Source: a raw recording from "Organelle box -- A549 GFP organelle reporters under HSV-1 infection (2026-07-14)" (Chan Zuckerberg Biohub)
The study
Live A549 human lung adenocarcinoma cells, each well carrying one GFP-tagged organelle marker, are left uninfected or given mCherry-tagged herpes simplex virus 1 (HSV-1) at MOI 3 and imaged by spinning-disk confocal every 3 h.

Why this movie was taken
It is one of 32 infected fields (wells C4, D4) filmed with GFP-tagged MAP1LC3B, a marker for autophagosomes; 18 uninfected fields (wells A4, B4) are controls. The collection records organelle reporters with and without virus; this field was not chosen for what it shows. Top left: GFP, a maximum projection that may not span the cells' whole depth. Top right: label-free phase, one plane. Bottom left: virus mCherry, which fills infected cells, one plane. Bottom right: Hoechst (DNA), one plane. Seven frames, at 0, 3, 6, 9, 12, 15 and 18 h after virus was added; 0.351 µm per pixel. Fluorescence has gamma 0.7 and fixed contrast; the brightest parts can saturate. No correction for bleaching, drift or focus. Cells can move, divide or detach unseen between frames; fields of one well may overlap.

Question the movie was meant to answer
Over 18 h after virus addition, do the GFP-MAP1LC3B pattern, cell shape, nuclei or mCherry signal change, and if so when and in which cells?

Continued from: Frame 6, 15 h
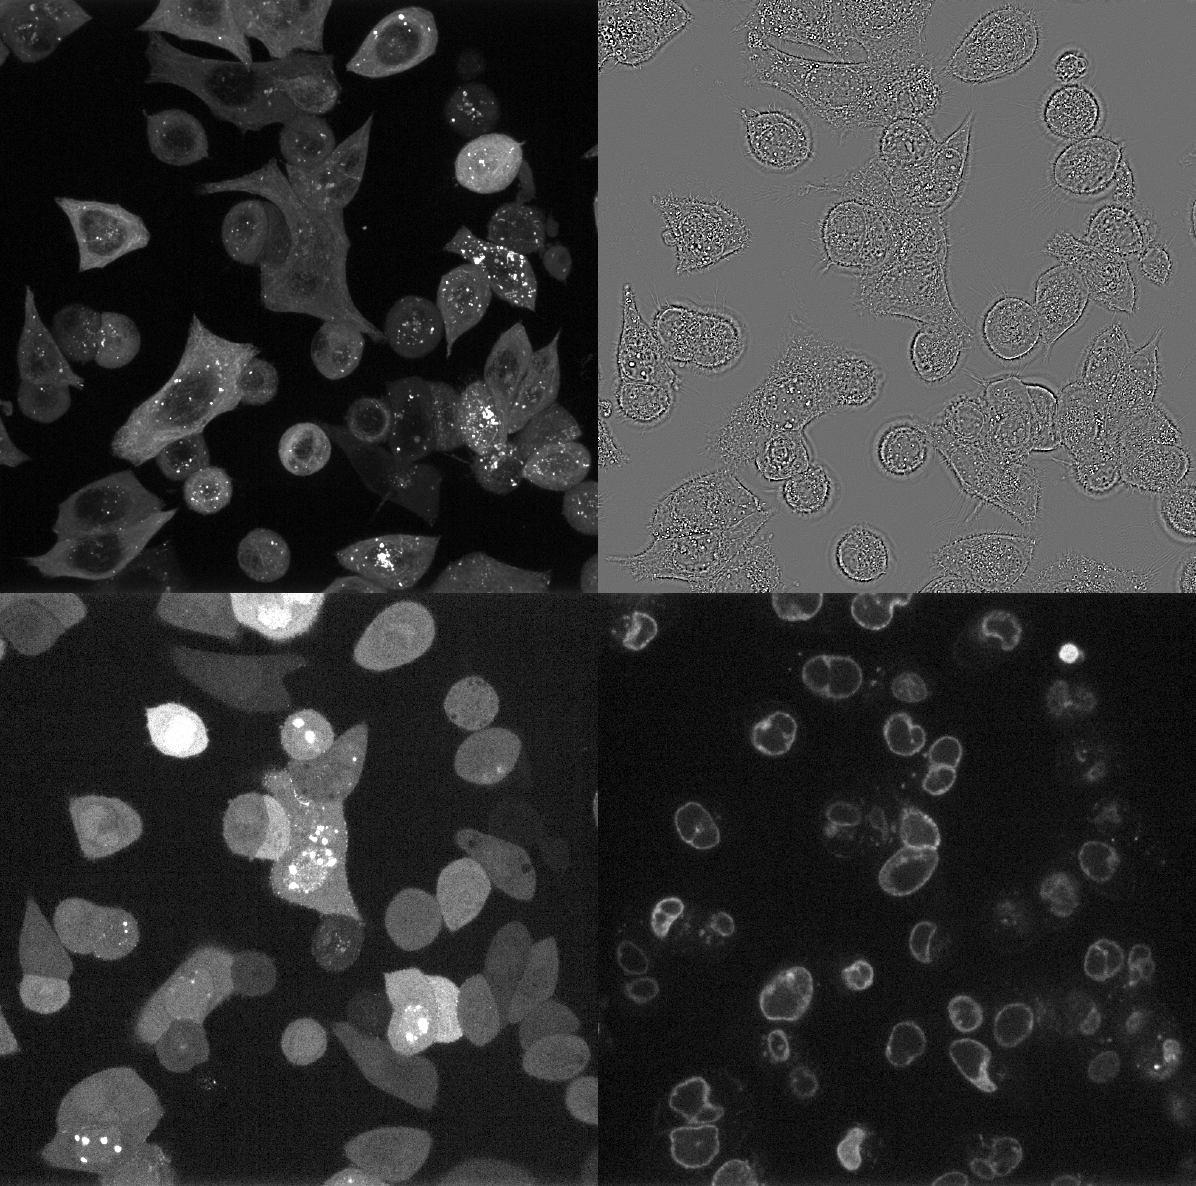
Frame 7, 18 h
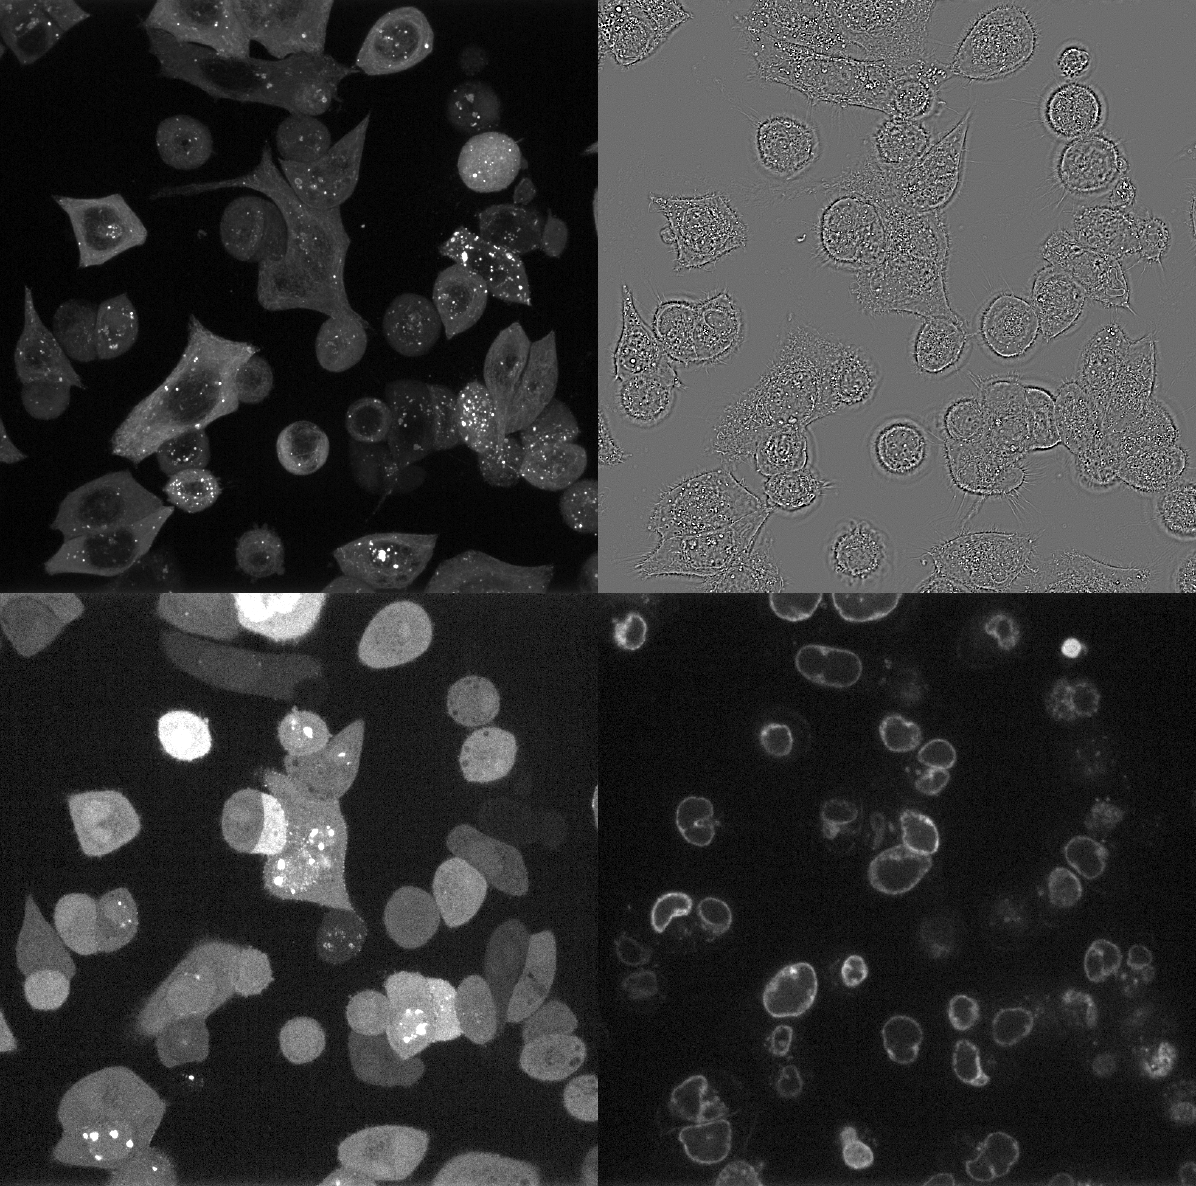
HSV-1 gene expression is still reaching late cells: two small rounded cells, one against the lower-right cluster and one against the bright cell left of centre, rise steeply in mCherry, and the crescent-shaped cell beside the large central cell brightens further. The central cell keeps its large nuclear mCherry bodies, while its arc outside the nuclei is no longer distinct.

Shape still changes both ways. The upper-left cell has retracted its pointed edges into a sphere, and the long-tailed cell below the lower-right cluster has pulled in, leaving thin retraction fibres, probably as adhesion fails.

A few small LC3B puncta reappear near the nucleus of that strongly mCherry-positive upper-left cell, so high expression does not always end with puncta lost; rounding may also stack them in projection. In the cell just above the central one, the many fine puncta of 12 h have been replaced by a few large ones, including LC3B rings about 2 µm across, perhaps swollen autophagosomes or LC3B on other vacuoles. The upper-right sphere stays mostly diffuse, while the lower-edge cell keeps its central cluster.

The lower cell that smoothed at 15 h is blebbing again, as at 0, 9 and 12 h. Its nucleus is lobed but neither condensed nor fragmented, and it still has no detectable mCherry or rim-weighted chromatin. It may be a stressed cell that escaped or delayed viral gene expression; its death is not shown.

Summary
HSV-1 delivers its genome to the nucleus and takes over transcription there. Here that takeover ran asynchronously through A549 cells whose GFP-LC3B reports the balance of autophagosome formation and clearance. At 0 h, flat cells held mostly diffuse LC3B, scattered puncta and no mCherry. By 3 h, one nucleus carried mCherry speckles, its chromatin moved outward, and many cells were retracting. By 6 h, cell cover had fallen from 76% to 46% of the field, leaving islands of spheres and wedges, and several cells held larger LC3B puncta. At 9 h, about two thirds of nuclei showed mCherry, some with large bodies, probably replication compartments; about half had rim-weighted chromatin, and two neighbours had most likely fused into one cell with two nuclei. From 12 to 18 h, mCherry reached about nine in ten nuclei and kept rising, but LC3B diverged: some cells lost their large puncta, while others kept, clustered or gained them. Most cells remained intact at 18 h, so this is infection with cytopathic change rather than wholesale lysis. Virus production and autophagic flux were not measured.

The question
The movie answers largely for when, less for why. All four features change. Cell shape changes first and most broadly (3–6 h), including cells without detectable mCherry. Chromatin is rim-weighted in one cell at 3 h, about a fifth at 6 h, half at 9 h and two thirds from 12–18 h. mCherry appears at 3 h in one cell, spreads at 9 h and continues through 18 h. Bright LC3B puncta rise from 84 in the field at 0 h to 205 at 9 h, while fine ones decline, then fall to about 140; they fade in the central cell (12 h) and upper-right sphere (15 h) but cluster in a lower-edge cell (15–18 h). LC3B therefore does not follow mCherry level consistently. Two uninfected fields kept spreading and dividing, with no mCherry, few rim-weighted nuclei and no comparable puncta rise, while two other infected fields repeated the retraction, chromatin change and a 9 h puncta peak. The changes thus go with virus addition, although inoculum effects, rounding in projection and single-plane mCherry still limit attribution in single cells.

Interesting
1. The large central cell most likely formed by fusion between 6 and 9 h: a neighbour disappeared, a second nucleus arrived, mCherry became continuous, and both nuclei gained mCherry bodies at 12 h. HSV-1 surface glycoproteins can drive cell-to-cell fusion [PMC8472851]. Confidence is fairly high, but one pair only. Test with minute-scale imaging and mixed cells carrying two membrane or cytoplasmic colours.

2. One lower-edge cell blebs at 0, 9, 12 and 18 h, respreads or smooths between, and never shows detectable mCherry or rim-weighted chromatin. It may resist or delay viral gene expression, and its blebbing began before infection could act. Death is not shown. A small upper-right body with condensed DNA (12–18 h) looks dead with little or no mCherry, whereas a cell that broke up nearby at 12 h was weakly mCherry-positive, so mCherry does not separate dying from surviving cells. Test with a caspase reporter and viral-protein staining.

3. Large mCherry bodies persist in some nuclei (lower-left cell, 9–18 h), appear only briefly in a small cell under the central one (12 h), and are not clear in the very bright upper-left cell. The tagged protein may join replication compartments only in some states, although saturation or focal plane could hide bodies. The difference is moderately certain, its cause uncertain. Test with ICP8 staining, viral-DNA labelling and z-stacks.

4. Rounding partly reverses despite mCherry, as in a top cell (6–9 h) and the upper-left cell (15 h, then rounded again at 18 h). Adhesion may be disrupted intermittently rather than lost. Confidence is moderate. Test with faster imaging of actin and focal adhesions against mock controls.

